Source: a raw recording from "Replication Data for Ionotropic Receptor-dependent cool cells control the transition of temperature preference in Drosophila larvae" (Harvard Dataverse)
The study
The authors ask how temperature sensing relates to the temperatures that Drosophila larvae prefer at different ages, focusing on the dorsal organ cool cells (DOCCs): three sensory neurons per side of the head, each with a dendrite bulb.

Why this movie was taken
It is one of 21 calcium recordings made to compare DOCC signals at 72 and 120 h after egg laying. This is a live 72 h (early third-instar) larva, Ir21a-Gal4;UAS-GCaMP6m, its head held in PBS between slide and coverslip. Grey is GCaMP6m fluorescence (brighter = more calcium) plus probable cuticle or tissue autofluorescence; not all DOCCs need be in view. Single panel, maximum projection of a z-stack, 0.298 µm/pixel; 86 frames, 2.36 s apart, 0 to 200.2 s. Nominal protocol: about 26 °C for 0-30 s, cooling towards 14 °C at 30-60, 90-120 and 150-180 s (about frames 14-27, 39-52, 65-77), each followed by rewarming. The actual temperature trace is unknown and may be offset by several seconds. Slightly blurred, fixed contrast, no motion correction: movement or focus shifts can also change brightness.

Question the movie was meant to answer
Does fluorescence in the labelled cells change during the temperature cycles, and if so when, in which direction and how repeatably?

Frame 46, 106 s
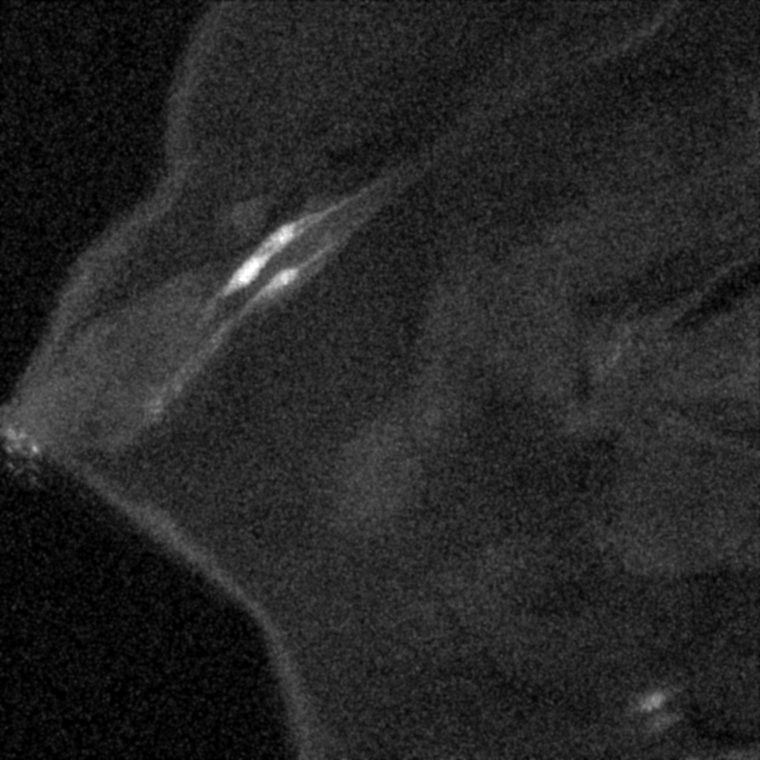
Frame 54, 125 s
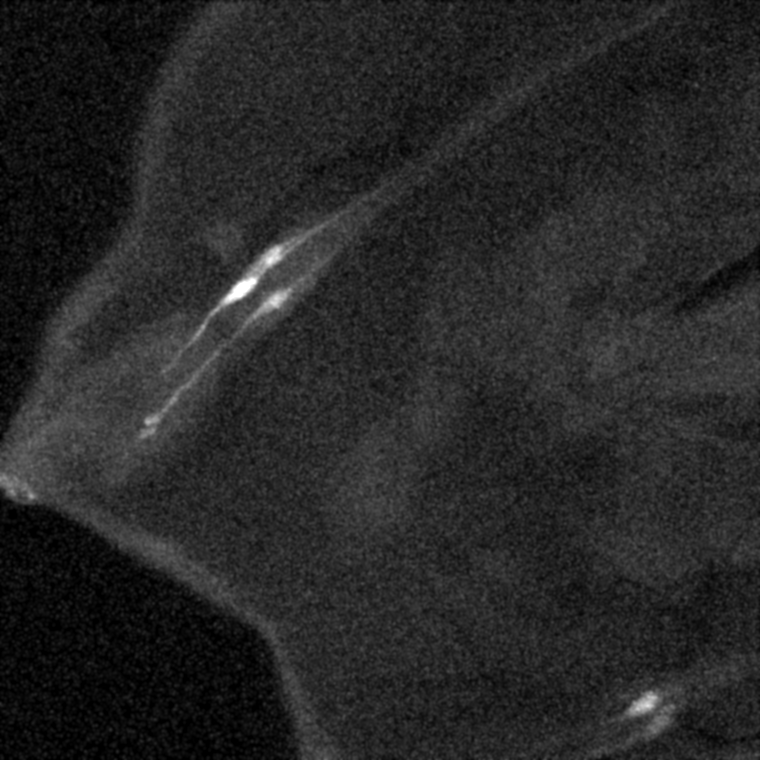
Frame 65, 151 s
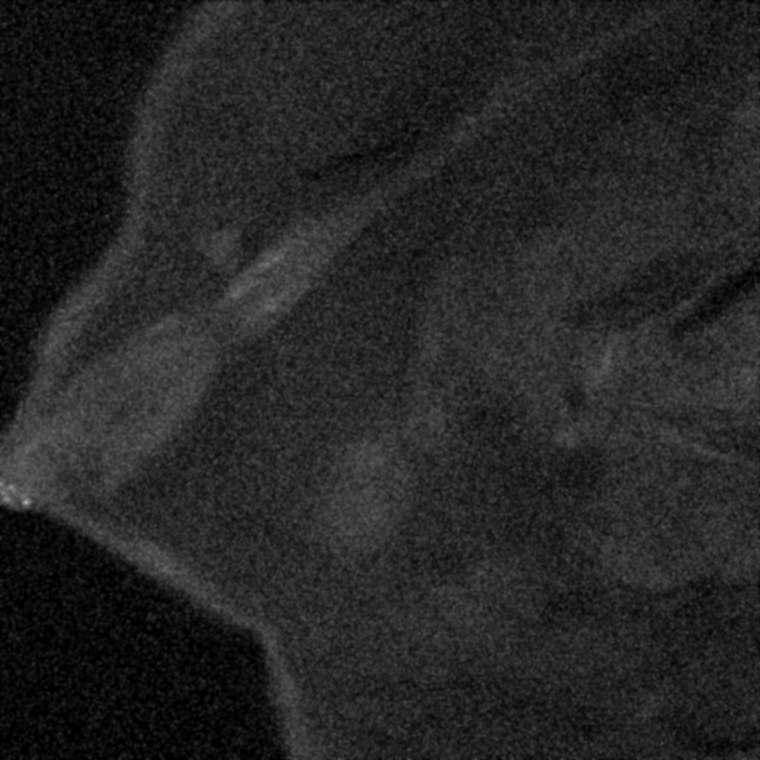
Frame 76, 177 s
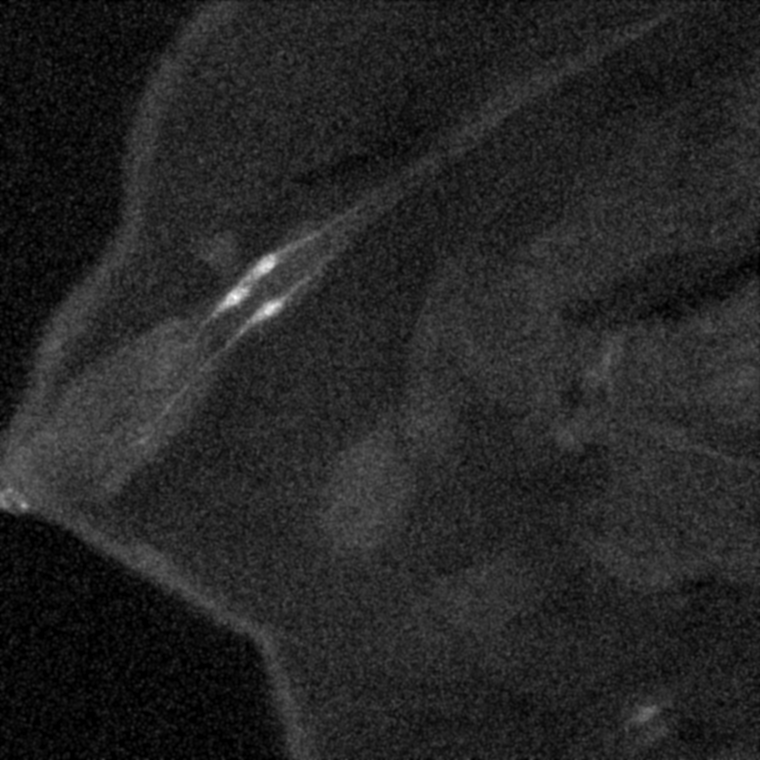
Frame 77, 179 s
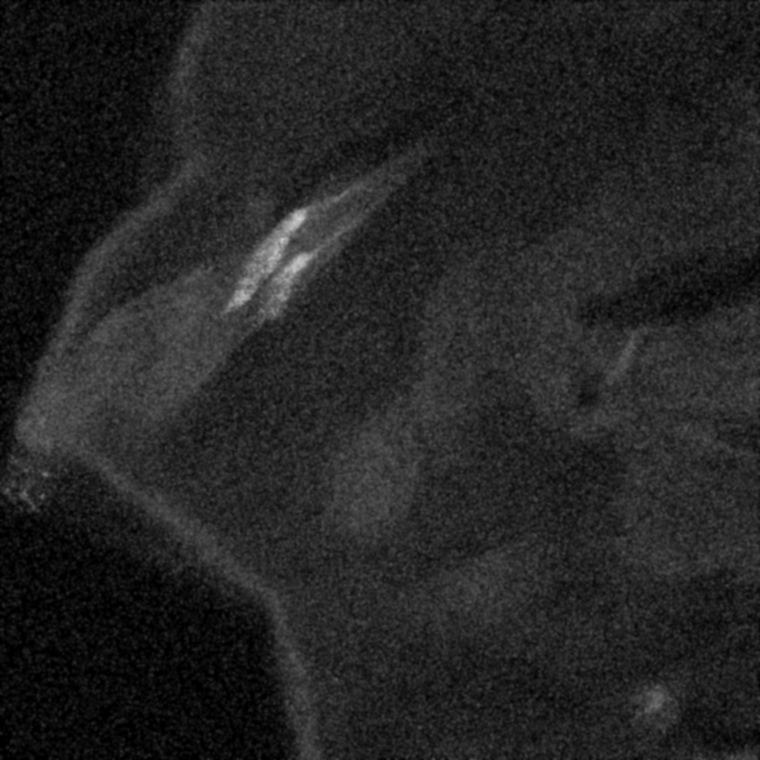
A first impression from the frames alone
The third cool cell is last on and last off, which a simple lower temperature threshold does not predict. Frames: in cycles 2 and 3 the side-by-side pair lights first (97 and 160 s). The tipward cell joins only at about 101 and 162-165 s, yet it stays bright after the pair has faded (137 s, and 188-193 s). Inference: a cell that only needed a lower absolute temperature should join last on cooling and leave first on rewarming. Last on and last off points instead to slower transduction, slower calcium clearance, or stronger buffering by more GCaMP. Other work already cited in the notes describes a slower, lower-threshold B-type cell; these frames favour the slow part over the threshold part. Caveat: in cycle 1 all three cells fall nearly together, and the tipward core dims first at 73 s.

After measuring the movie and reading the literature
Front cool-sensing neuron sometimes lights and fades late
In a fly larva's cold-sensing organ the frontmost of three cool cells dimmed later than the other two in 5 of 6 cooling cycles from two larvae, but it was both last to light and last to fade in only 3 of those 6, and tissue movement could account for some of the delay.

The decisive tests could not be run: there is no temperature trace, raw stack or red reference here. What follows is the order of brightness only.

Each dorsal organ holds three cool cells. Here two somata lie side by side and a third sits nearer the tip. PMC11459462 gives the most anterior cell as B-type, so the tipward cell is probably B-type (inference).

The reader's observation holds in cycles 2 and 3. Only the pair is lit at frames 42-43 and 69. With clipped pixels masked, the tipward cell reaches half height about 6 s and 2.5 s after the pair, and half-fall 1.4-2.2 s and 2.5-3.6 s after it. Part of the visible lateness is its higher peak. In cycle 1 it saturates and, after reconstruction, falls earlier than the pair. That counts against the claim.

In a second 72 h larva, the only other movie where three somata could be timed, the front cell is late off in 3 of 3 cycles, by about 1.5-2 frames in cycles 2 and 3, without being the brightest. It is late on in only 1 of 3. Over both larvae, late off holds in 5 of 6 cycles, late on in 4 of 6, and both together in 3 of 6. The paired claim is therefore weaker than the offset alone.

Maximum projection could have produced some of this. A movement at frames 76-78 raised the tipward cell and lowered the pair. Position also changes during the cycle 2 rise and cycle 3 fall, and the second larva's cells drift by up to about 20 px. In a third movie a tipward spot appears only after a movement. The cycle 3 onset is the cleanest event, because the field is laterally still. Slice order adds up to one frame.

On mechanism, a lower threshold alone predicts early offset and disagrees with 5 of 6 cycles, although the reversed cycle 1 would fit it. Slow clearance or buffering is not favoured: decay constants overlap (5.6-6.5 s against 5.1-7.4 s), though small differences are not excluded. A later start of the fall, from slower drive or from a pair that quits early on warming, fits better but is untested.

The source paper pools the cells. Late onset of B-type cells is in print. Only the late offset remains as possibly new, from two organs, and Klein 2015, not opened, may already show it.

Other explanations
1. Axial movement through a maximum-projected stack: the frame 76-78 jump proves it can raise T and lower the pair; cycle 2 rise, cycle 3 fall and the other2 falls all occur with position changes. Against: the cycle 3 onset lag occurs in laterally still frames. About 0.25 for the offset lag.
2. Higher or clipped peak with the same decay: explains part of the main movie's visible lateness; does not explain other2, where T is not the brightest. About 0.2.
3. Slice order within one stack: at most one frame. It could make the small lags (main cycle 2 offset, about half of cycle 3), not the 2.4-frame cycle 2 onset or the 1.5-2 frame other2 offsets. About 0.05.
4. Slower calcium clearance or buffering: predicts longer decay; constants overlap, so not favoured, but scatter is about 2 s and other2 decay was not fitted. About 0.1.
5. Lower temperature threshold alone: predicts early off, against 5 of 6 cycles. Threshold plus lag stays possible; the reversed cycle 1 fits a threshold.
6. The pair is rate-sensitive and quits early on warming: not separable from a slow T.
7. In other2 cycles 2-3, a warmer threshold for T also fits; the late onsets elsewhere argue against it.

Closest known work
PMC11459462 (opened): same lab, driver, age and imaging. B-type is the most anterior DOCC; A-type cells typically respond more quickly and concurrently; B-type cells took longer to be activated upon cooling (its Supplementary Fig 5A, and Klein 2015). Same: late onset of the front cell. Differs: no statement on order of offset in the passages read. What is left as new is only the late offset. It cites Klein 2015 for activation at about 32 °C (A) and 26 °C (B); Klein 2015 and Hernandez-Nunez 2021 were not opened and may show offsets. PMC9701816 (opened by keyword), PMC4851551 (opened by keyword; pooled traces) and PMC10641456 (opened by keyword): no A/B offset timing seen.

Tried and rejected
Raw disc means were set aside for the main movie because T clips in cycles 1-2 and replaced by clip-masked fits. Absolute-level crossings exaggerate the late offset. other3 and other4 could not be timed. The opposite dorsal organ of the main movie leaves the field and was not traced. Calling other2 nearly motion-free was wrong: its somata drift by up to about 20 px. A guessed id opened an unrelated paper.

